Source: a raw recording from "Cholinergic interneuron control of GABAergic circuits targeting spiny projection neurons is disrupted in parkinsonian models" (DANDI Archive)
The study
The authors ask how striatal cholinergic interneurons influence GABAergic circuits acting on spiny projection neurons, comparing healthy mice with Parkinson's disease models. One part images acetylcholine release in 280 µm sagittal brain slices.

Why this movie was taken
It is one of many repeated trials collected to compare electrically evoked acetylcholine release in control and model mice. This is a control male C57BL/6 mouse (mouse 2 of its group, slice 3, field 2, trial 2). Two-photon imaging (920 nm) shows GRAB-ACh3.0, a membrane sensor that brightens when it binds extracellular acetylcholine. Left: fluorescence, fixed linear contrast. Right: dF/F against the 3 s before the pulse, from -20% (black) to +150% (white). The scanned disc is 50 µm across; black corners and the central dot are unscanned. The clip has 163 frames over 0 to 8.323 s, about 51 ms apart. A single electrical pulse is logged at 4.95 s, from a bipolar electrode outside the field. Frames are smoothed over 3 frames in time and also in space, more strongly on the right, so timing and fine detail are blurred. Fine flicker is photon noise. Motion and bleaching were not corrected. Any drug present is not stated in the caption, and no structures are labelled.

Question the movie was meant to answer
Does the acetylcholine sensor signal change around the single pulse and, if so, when, where, how much and for how long?

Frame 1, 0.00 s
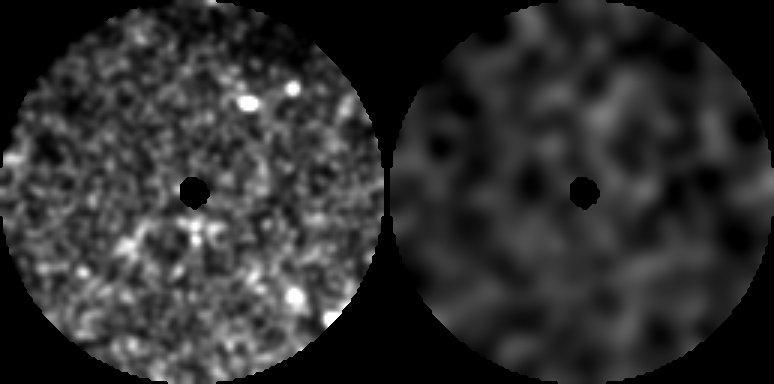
The tissue is striatal neuropil, a dense felt of spiny projection neuron dendrites, axons and glia. Cholinergic interneurons make up only a percent or two of striatal neurons, but their axons branch so heavily that release sites probably lie within micrometres of any point in this 50 µm disc (neighbouring sites are estimated at 2-3 µm apart; PMC8878708). In slices these cells often fire spontaneously, and what they release is thinned by diffusion and broken down by acetylcholinesterase. GRAB-ACh3.0, built on a muscarinic receptor, brightens when acetylcholine binds it at the cell surface, so it reports transmitter outside cells, more slowly than the transmitter itself comes and goes. The single pulse at 4.95 s should excite cholinergic axons directly, and will test how much acetylcholine they release and how quickly the signal is cleared.

For now the slice is unstimulated. The sensor is spread through a fine-grained meshwork, as expected for membranes of thin processes too small to resolve. The darker patches, including one at the upper edge, are probably cell bodies or fibre bundles that carry little sensor; the few intense spots may be sensor aggregates or autofluorescent deposits. Sensor signal averages about 8% above the pre-pulse reference over the whole field, under mottling that photon noise can explain. That broad excess at the very start of scanning is more likely sensor that has not yet bleached or settled under the laser than a release event, though a higher acetylcholine tone cannot be excluded from one frame.

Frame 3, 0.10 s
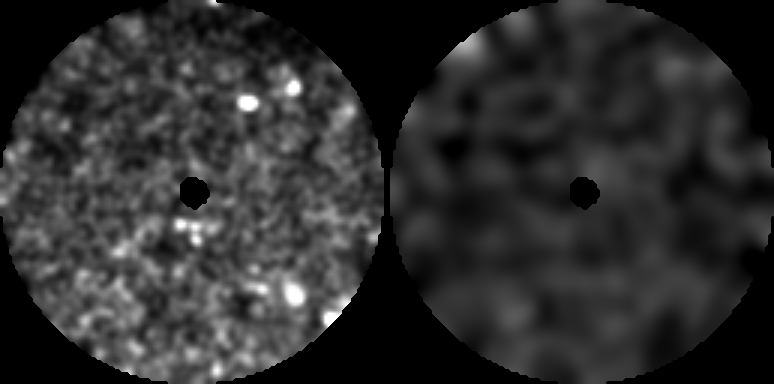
The cholinergic axons give no sign of a coordinated release over this tenth of a second. GRAB-ACh3.0 holds about 7-8% above its later pre-pulse level across the neuropil, evenly and without rising, while the faint mottling reshuffles from frame to frame instead of growing or spreading from a source. One small patch at the upper left rim of the field brightens over these frames, but at the edge of the disc, where few photons are averaged, that is no firm evidence of local release.

The intense spots keep their places while the surrounding mesh flickers, which fits fixed sensor clusters or autofluorescent deposits better than sites of transient release; they sit near the display ceiling, so small brightness changes in them would not show. The steady signal does not show that the interneurons are silent. Acetylcholine from a few spontaneously active axons could be broken down before it binds enough sensor to rise above the noise, or could be part of the raised starting level.

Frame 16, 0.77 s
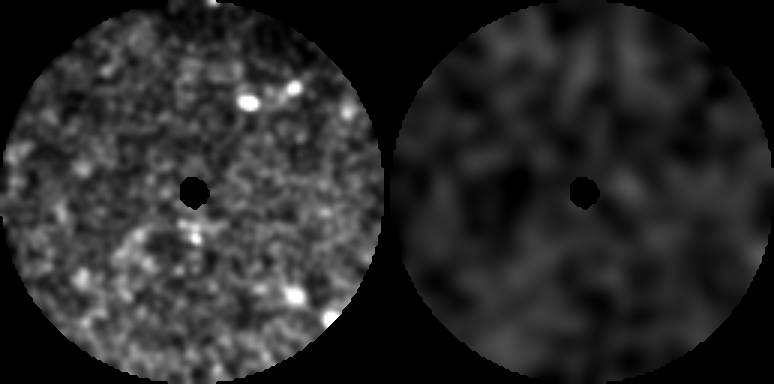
The cholinergic axons still show no coordinated release. GRAB-ACh3.0 stays about 7-9% above its later pre-pulse level until roughly 0.6 s, then drops to about +3% by 0.72-0.77 s over all parts of the field. In this study's other single-pulse trials the sensor also starts a few percent high and fades within a second or two, so early bleaching or settling under the laser is the likelier cause; falling acetylcholine tone remains possible. The bright patch at the rim at 0.10 s is gone by 0.21 s. In other trials the sensor needs a few tenths of a second to dim after evoked release, so the abrupt loss strengthens the case for noise. The brief glow beside the unscanned centre at 0.21 s is equally short-lived.

What persists is structure. Just below the centre, a dark patch about 4 by 6 µm keeps a partial brighter border in most frames. It is probably a large process, or a cell body cut near its edge, with sensor in the surrounding membranes and little inside. The field has not visibly shifted, so the same neuropil is being sampled.

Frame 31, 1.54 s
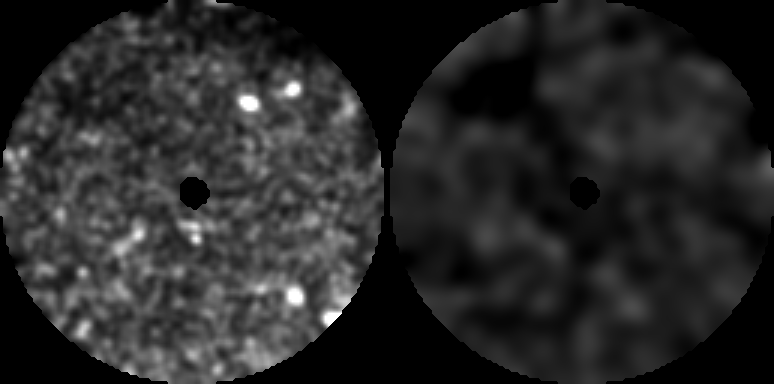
The cholinergic axons still produce no coordinated release, and GRAB-ACh3.0 continues to settle, from about +4% near 0.9 s to within a few percent of its pre-pulse reference by 1.3-1.5 s. The largest local departure is a dim patch toward the upper left at 1.54 s. A local fall in acetylcholine tone could dim the sensor, but this patch is absent at 1.44 s, and similar dips appear elsewhere at 0.92 and 1.28 s. As the sensor releases acetylcholine slowly, such scattered, abrupt dips are more likely photon noise. A glow beside the unscanned centre returns at 1.44 s and is gone by 1.54 s. Its recurrence there would fit a repeatedly active release site, but its brevity and position at a scan margin favour noise.

The border around the dark profile below the centre is less distinct at 1.54 s, within the flicker seen before. The dF/F baseline covers about 1.95-4.95 s, so these frames precede it. Their slow, field-wide decline means that early bleaching or a drift in acetylcholine tone is present; the sensor alone cannot separate the two, though bleaching is the simpler reading.

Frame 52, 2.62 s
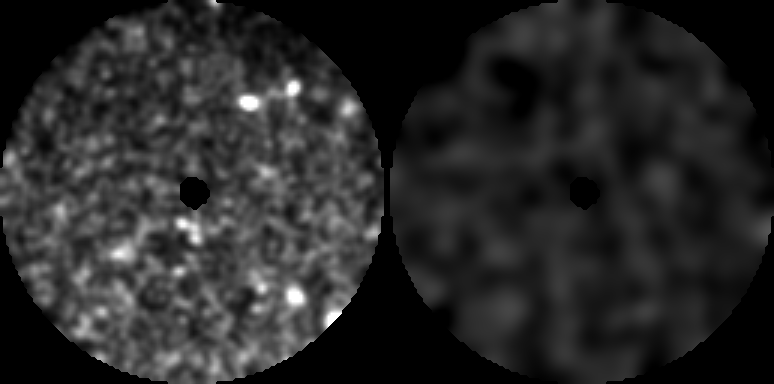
The cholinergic axons still produce no coordinated release in this second, and GRAB-ACh3.0 stays within a few percent of baseline across the neuropil. In other slice work these interneurons often fire at a few spikes per second, so some have probably fired here. Out of step, their small releases would blend into a steady sensor occupancy, which dF/F cannot separate from no release at all.

The dim patch at 1.54 s is gone by 1.75 s, but smaller dips recur in the same upper-left neuropil at 1.90 and 2.62 s. Resting fluorescence is lower there, so the same photon noise makes larger dF/F swings; a pause in local cholinergic firing is less likely, as recovery is abrupt.  A glow at the upper-right rim at 2.47 s is also gone by 2.62 s.

The border of the dark profile below the centre is clear again from 1.75 s, supporting a fixed structure. The baseline window, open since about 1.95 s, is sampling quiet tissue whose sensor signal is still easing down by roughly 2% per second.

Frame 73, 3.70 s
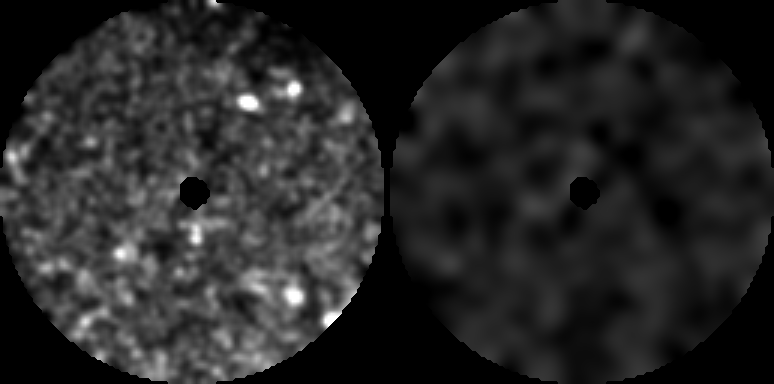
The cholinergic axons still produce no field-wide release, and GRAB-ACh3.0 shows no rise across the neuropil, only a slow sag of about 1% per second. Because these frames belong to the baseline window, that window's average is zero by construction and says nothing about tone; the residual slope is what can be read. It continues the fade since scanning began, so bleaching is the simplest cause, with a small fall in acetylcholine tone not excluded.

The nearest thing to a local signal is a faint rise at the upper-left rim, present at 2.77, 2.98 and 3.19 s and gone by 3.34 s. A few tenths of a second would suit a small spontaneous release better than the earlier one-frame glows. However, it is weak, shifts in shape and lies at the same noisy rim as the 0.10 s patch, so noise remains likelier.

Sensor-bearing membrane above the dark profile below the centre shows as a thin arc, clearest at 3.34 s, which could be the profile's own edge or a fine process running past it.

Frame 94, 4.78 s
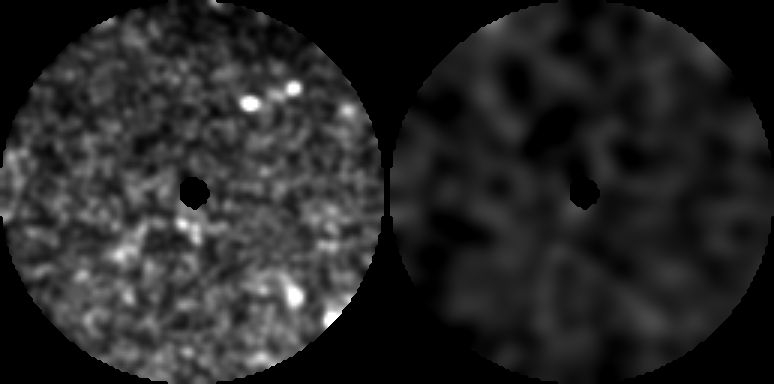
The cholinergic axons reach the eve of the pulse, about 0.17 s away, without any visible coordinated release, and GRAB-ACh3.0 shows no ramp across the neuropil. Local glows beside the unscanned centre at 3.90 s, at small spots in the upper left at 4.42 s and at the upper-left rim at 4.62 s each fade or change shape by the next frame shown. The upper-left dip at 4.78 s is equally new, and matches the earlier swings in that dim neuropil. A release event or a firing pause should outlast these because the sensor responds slowly, so photon noise remains the better explanation.

The dark profile below the centre keeps its sensor-bearing border, fairly complete at 4.42 s, which favours a membrane-bounded cell body or large process over a chance gap. With the tissue in place and resting signal level, a rise after 4.95 s that is broad and lasts several frames could be attributed to evoked acetylcholine.

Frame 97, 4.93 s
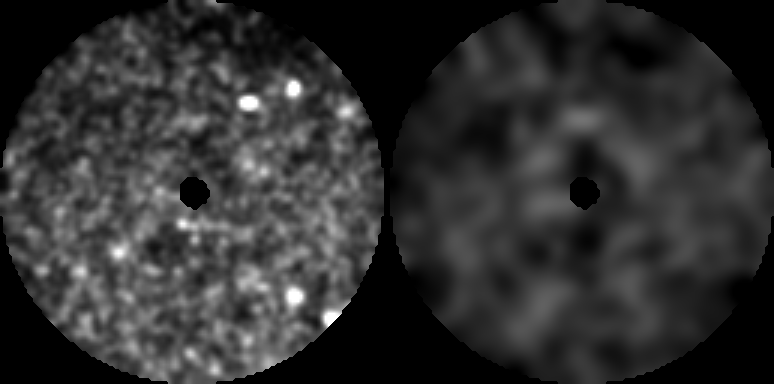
Acetylcholine is rising across the neuropil. GRAB-ACh3.0 is at its resting level at 4.83 s and barely above it at 4.88 s, but by 4.93 s the whole field averages about 13 percentage points brighter than just before, against frame-to-frame scatter of about 1. Earlier flicker brightened isolated spots, whereas this lift appears in many separate places at once, as expected if many cholinergic axon branches release together.

The rise seems to precede the 4.95 s pulse, but averaging over three frames mixes in light recorded just after it, and the pulse falls within the frame that begins at 4.93 s, so it is no evidence of anticipatory or spontaneous release. Neuropil around the centre is already up by about 17%, the outer rim by about 10%. The same centre-first order appears in this study's other trials, so it probably reflects the order in which each frame is scanned, not acetylcholine spreading outward.

The dark profile below the centre and neuropil at the upper edge remain dim, perhaps because they hold little sensor membrane; noise still shapes the patches. Evoked release should keep this signal climbing.

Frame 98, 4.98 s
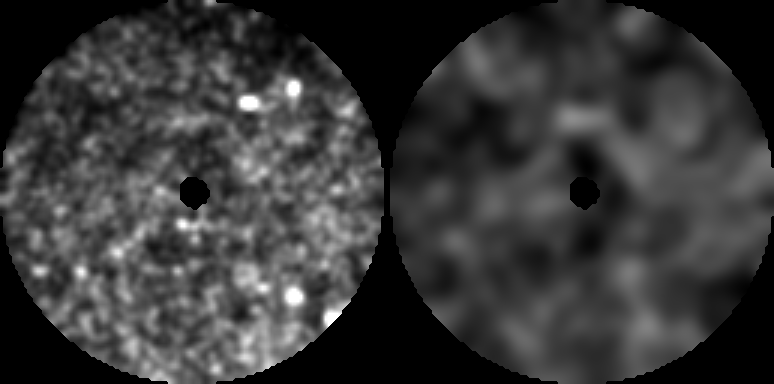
Acetylcholine sensor occupancy is near its peak, within about one frame of the pulse. GRAB-ACh3.0 averages about 22 percentage points above its level just before, some twenty times the frame-to-frame scatter, which makes coordinated release from many electrically excited cholinergic branches the clear reading. Both halves of the neuropil brighten, the right by about 25% and the left by about 19%, with small patches in the lower right near +50 to +60%. The arc above the unscanned centre and the strip to its right, already raised at 4.93 s, also brighten.

The response is uneven. The upper-left quarter gains only about 15%, and a pocket within it stays near baseline. Fewer recruited branches could explain that, but resting fluorescence is lower there, so background dilutes the change and noise distorts it more; no direction of spread can be read from one step. Gaps hugging the centre lie at the scan margin, where the signal is unreliable.

Sensor binding lags release, so even a brief axonal volley could hold the signal up over the next frames.

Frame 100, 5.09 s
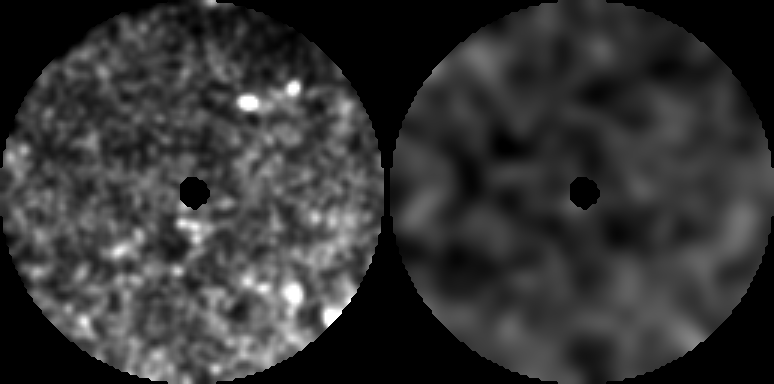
The acetylcholine signal crests and turns over. GRAB-ACh3.0 holds at about +20% across the field at 5.03 s, then falls to about +15% by 5.09 s, roughly a tenth of a second after the pulse. A single volley followed by falling acetylcholine fits: once diffusion and esterase have lowered the transmitter, no new binding offsets the sensors that let go.

The decline is uneven. The right half holds near +20% at 5.09 s while the left is near +13%, and the outer rim is still about +23% when neuropil around the centre is down near +10%. More release, or slower loss, toward the right and the rim is possible, although small regions are noisy. Scan order cannot explain the left-right difference.

The band above the unscanned centre, bright from 4.93 to 5.03 s, has gone by 5.09 s. Averaging spreads each sample over three frames, so the episode may rest on only about two raw samples; a brief local hot spot of release and a noise peak riding on the broad response both remain possible. A pocket of the dim upper-left neuropil still shows dark gaps of changing shape, so individual recruited branches cannot be mapped.

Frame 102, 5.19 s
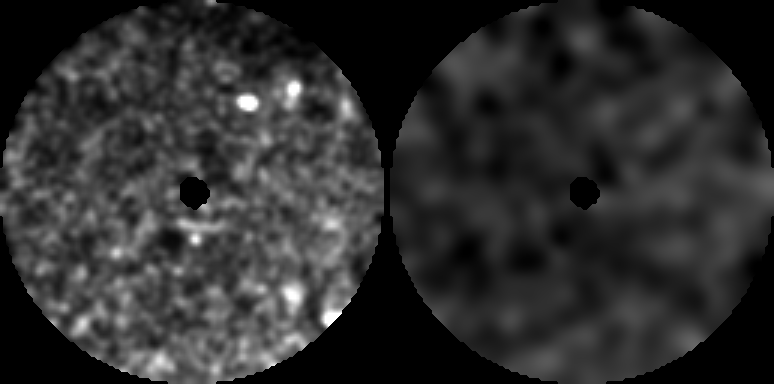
Acetylcholine is being cleared, and GRAB-ACh3.0 is dimming as bound transmitter comes off. The field average falls smoothly from about +15% at 5.09 s to +11% at 5.14 s and +8% at 5.19 s, so the response has dropped below half its peak by about 0.24 s after the pulse. The decline is broad rather than tied to one spot, which fits many release sites falling silent together while diffusion and esterase prevent rebinding.

The frames at 5.14 and 5.19 s share no raw data with 4.98 s, so one bright sample or an electrical artefact cannot explain the response. The pace is ordinary for this preparation: in other single-pulse trials of the study the sensor fades with time constants of about 0.2-0.4 s. In other striatal slices, inhibiting acetylcholinesterase prolongs the decay of this sensor's evoked signal (PMC13449880), so its fade depends at least partly on clearance.

More signal remains in the right half, about +13% at 5.19 s, than in the left, about +5%. Stronger release or slower clearance there is possible; the dim left-sided neuropil is noisier, but the difference is larger than any sustained one before the pulse.

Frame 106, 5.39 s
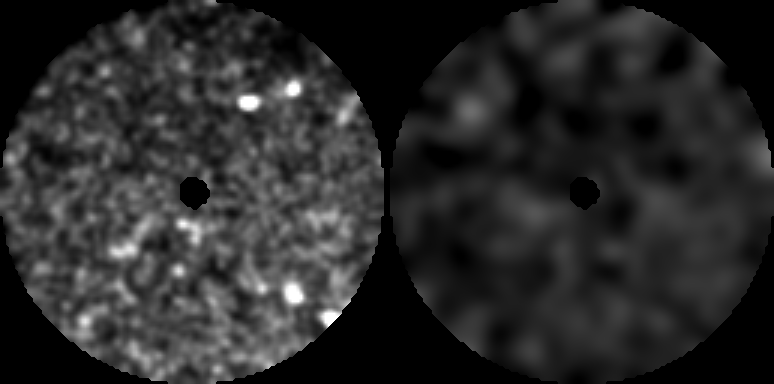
Acetylcholine sensor occupancy is falling toward its resting level, with no sign of a second wave of release. GRAB-ACh3.0 eases from about +6% at 5.24 s to +3% at 5.39 s across the field. Since it stood about 1% below the reference just before the pulse, some 4-5 points of the response still remain, mostly in the right half. The whole response follows a roughly exponential fade with a time constant near 0.25 s, as expected when acetylcholine from one volley is removed and the sensor lets go.

The neuropil above the unscanned centre dips below baseline at 5.29-5.34 s, locally to -20% or lower, then breaks into smaller gaps by 5.39 s. Cholinergic interneurons can pause after excitation, which could lower tone, but a patch this local and changeable, seen in overlapping averages, is more likely noise. The upper-left glow, strongest at 5.39 s, lies in the same noisy region. The intense deposits stay in place, so sideways drift does not explain the fade.

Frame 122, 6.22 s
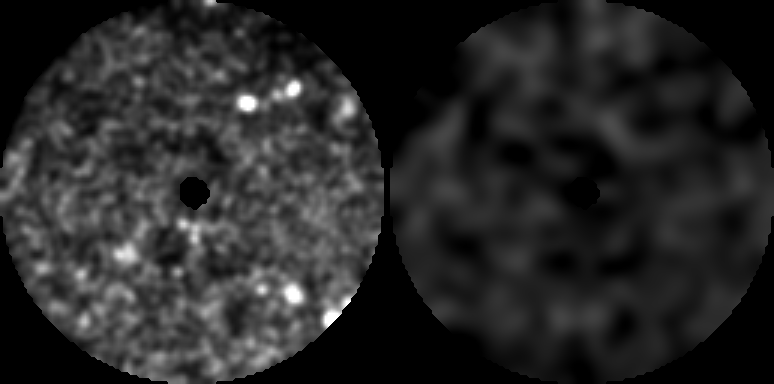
The cholinergic axons give no sign of further release, and the acetylcholine signal finishes its return to rest. GRAB-ACh3.0 keeps a faint tail at 5.50-5.55 s, still about 5 points above its level just before the pulse, and merges with the noise by about 5.7 s. The response therefore lasts roughly 0.7 s, after which mottling like that before the pulse is all that remains. The upper-left glow at 5.39 s is gone by 5.55 s, too quickly for a convincing late release site.

In other work, cholinergic interneurons often pause for about 200 ms after excitation (PMC8878708). Here no field-wide undershoot follows, but so short a pause could hide inside the sensor's own tail, tone may have been too low for one to show, or none occurred. The neuropil above the unscanned centre dips again, broadly at 5.65 s and in smaller patches at 6.06-6.22 s, but recovers between, which fits noise in dim tissue better. The upper-left rim darkens at 5.96 and 6.22 s with partial recovery at 6.06 s; its few photons make a local acetylcholine fall hard to claim.

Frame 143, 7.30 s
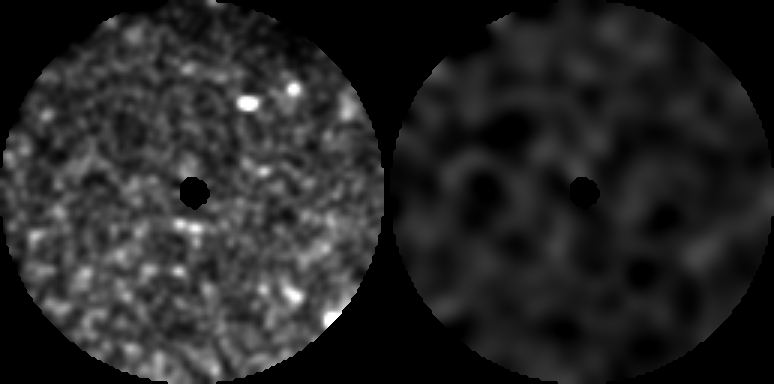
Acetylcholine stays at its resting level, and the cholinergic axons show no second volley or delayed rebound up to about 2.3 s after the pulse. GRAB-ACh3.0 remains near baseline across the neuropil, sagging to about 2% below it in continuation of the slow pre-pulse fade, which bleaching can explain. The single pulse thus left no visible lasting change in tone. That fits a brief release followed by clearance. In other work, muscarinic autoreceptors also restrain these axons after release, but nothing here tests that.

The nearest thing to a local event is a faint glow in the upper-right neuropil at 6.58 and 6.78 s, but it shifts between those frames and is gone by 6.94 s. Ring-shaped dips left of the centre at 6.94 and 7.30 s differ in position and are missing at 7.09 s, so they are noise rather than a cell outline. By contrast, the dark profile below the centre is still bordered by sensor at 6.78-6.94 s, a sign that the same tissue is being sampled, although its edge is fainter at 7.30 s.

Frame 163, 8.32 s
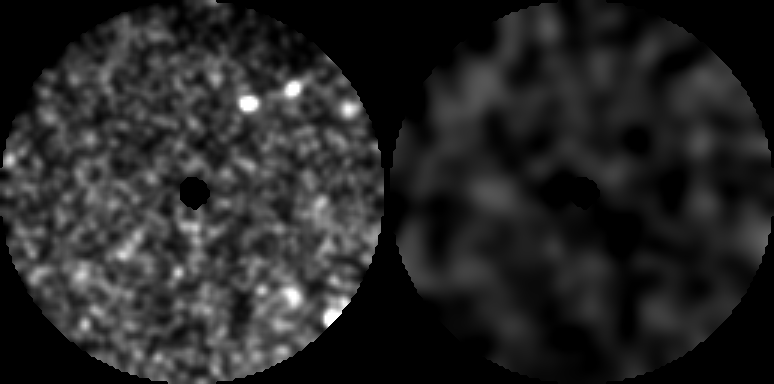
Acetylcholine stays at its resting level to the end of the trial, about 3.4 s after the pulse, and the cholinergic axons show no late release. GRAB-ACh3.0 mottling reshuffles about 2% below baseline from 7.45 to 8.17 s. The stronger patches at 8.32 s, in the upper left and left of the centre, come with equally marked dips; the last frame has no later neighbour to average with, so extra noise is likelier than new release. The dark profile below the centre is clearly bordered again at 7.66-7.96 s, so the same tissue is still in view.

Over the trial, the only abrupt field-wide rise is the response to the pulse, about 22 points above the preceding level on average, fading with a time constant near 0.25 s and gone by about 0.7-0.8 s. It almost certainly reports acetylcholine released by many cholinergic branches at once and then cleared. The size is modest beside the study's other control trials that I compared, which rise by about 59-76 points; few recruited axons, distance from the electrode, autoreceptor restraint or background fluorescence could each explain that. The decay is ordinary, but one trial leaves the spatial pattern uncertain.

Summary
Cholinergic interneurons supply striatal neuropil with densely branched axons. Diffusion and acetylcholinesterase clear what they release, and GRAB-ACh3.0 reports what reaches membranes outside the cells. From the start, the sensor faded from about 8% above the pre-pulse reference to that level over roughly two to three seconds, most likely bleaching or settling under the laser, since other trials also start high; a fall in acetylcholine tone cannot be excluded. No field-wide rise occurred before the pulse, so any spontaneous release was too small or too asynchronous to separate from noise or steady tone.

At the 4.95 s pulse, the sensor rose across most of the neuropil within about one frame, peaked at 4.98-5.03 s about 22 percentage points above the level just before, and faded with a time constant near 0.25 s, merging with noise by about 5.7 s. This almost certainly reports acetylcholine released together by many electrically excited axon branches, followed by clearance. No second release, lasting tone change or field-wide undershoot followed through 8.32 s. Fixed bright deposits and a recurring dark profile show that the tissue stayed in view.

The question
Yes, the signal changed with the pulse. Averaged over the disc, it rose by about 22 points, some twenty times the frame-to-frame scatter of about 1, with small patches near +50 to +60%. It covered most of the field and was stronger on the right (about +25%) than on the left (about +19%). It rose within about one frame of the pulse, fell below half its peak about 0.24 s after it, and was gone by about 0.7-0.8 s. The apparent start at 4.93 s comes from averaging and from the pulse falling within that frame; the centre-first order, also seen in other trials, probably reflects scan order. The same pulse-locked shape in other trials supports evoked release, but there is no unstimulated or blocked-release control, and one trial says nothing about the disease models.

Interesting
First, the response was small but not unusually quick. Three other control trials rose by about 59-76 points and decayed with time constants of about 0.2-0.4 s. Amplitude may therefore depend on how many axons the electrode recruits, or on sensor and background at this site, while a similar clearance process shapes the decay. Confidence is moderate. In other striatal slices, esterase inhibition prolongs this sensor's decay without a significant change in the single-pulse peak (PMC13449880); repeating that here, and varying stimulus strength, would test both ideas.

Second, the right half rose more and stayed brighter longer than the left, a difference larger than any sustained one before the pulse. Recruited cholinergic axons could be unevenly distributed, but lower resting fluorescence in the upper left dilutes and distorts the change there. Confidence in the difference is moderate, in its cause low; it should recur across trials of this field, and could be compared with saturating acetylcholine responses and labelled cholinergic axons.

Third, a dark profile about 4 by 6 µm below the centre repeatedly had a sensor-bearing border. It may be a large process or a cell body cut near its edge. I am confident that it is a fixed structure, as it stands out in the average of all frames, but unsure of its identity; a z-stack with a cell fill or cell-type marker would resolve it.

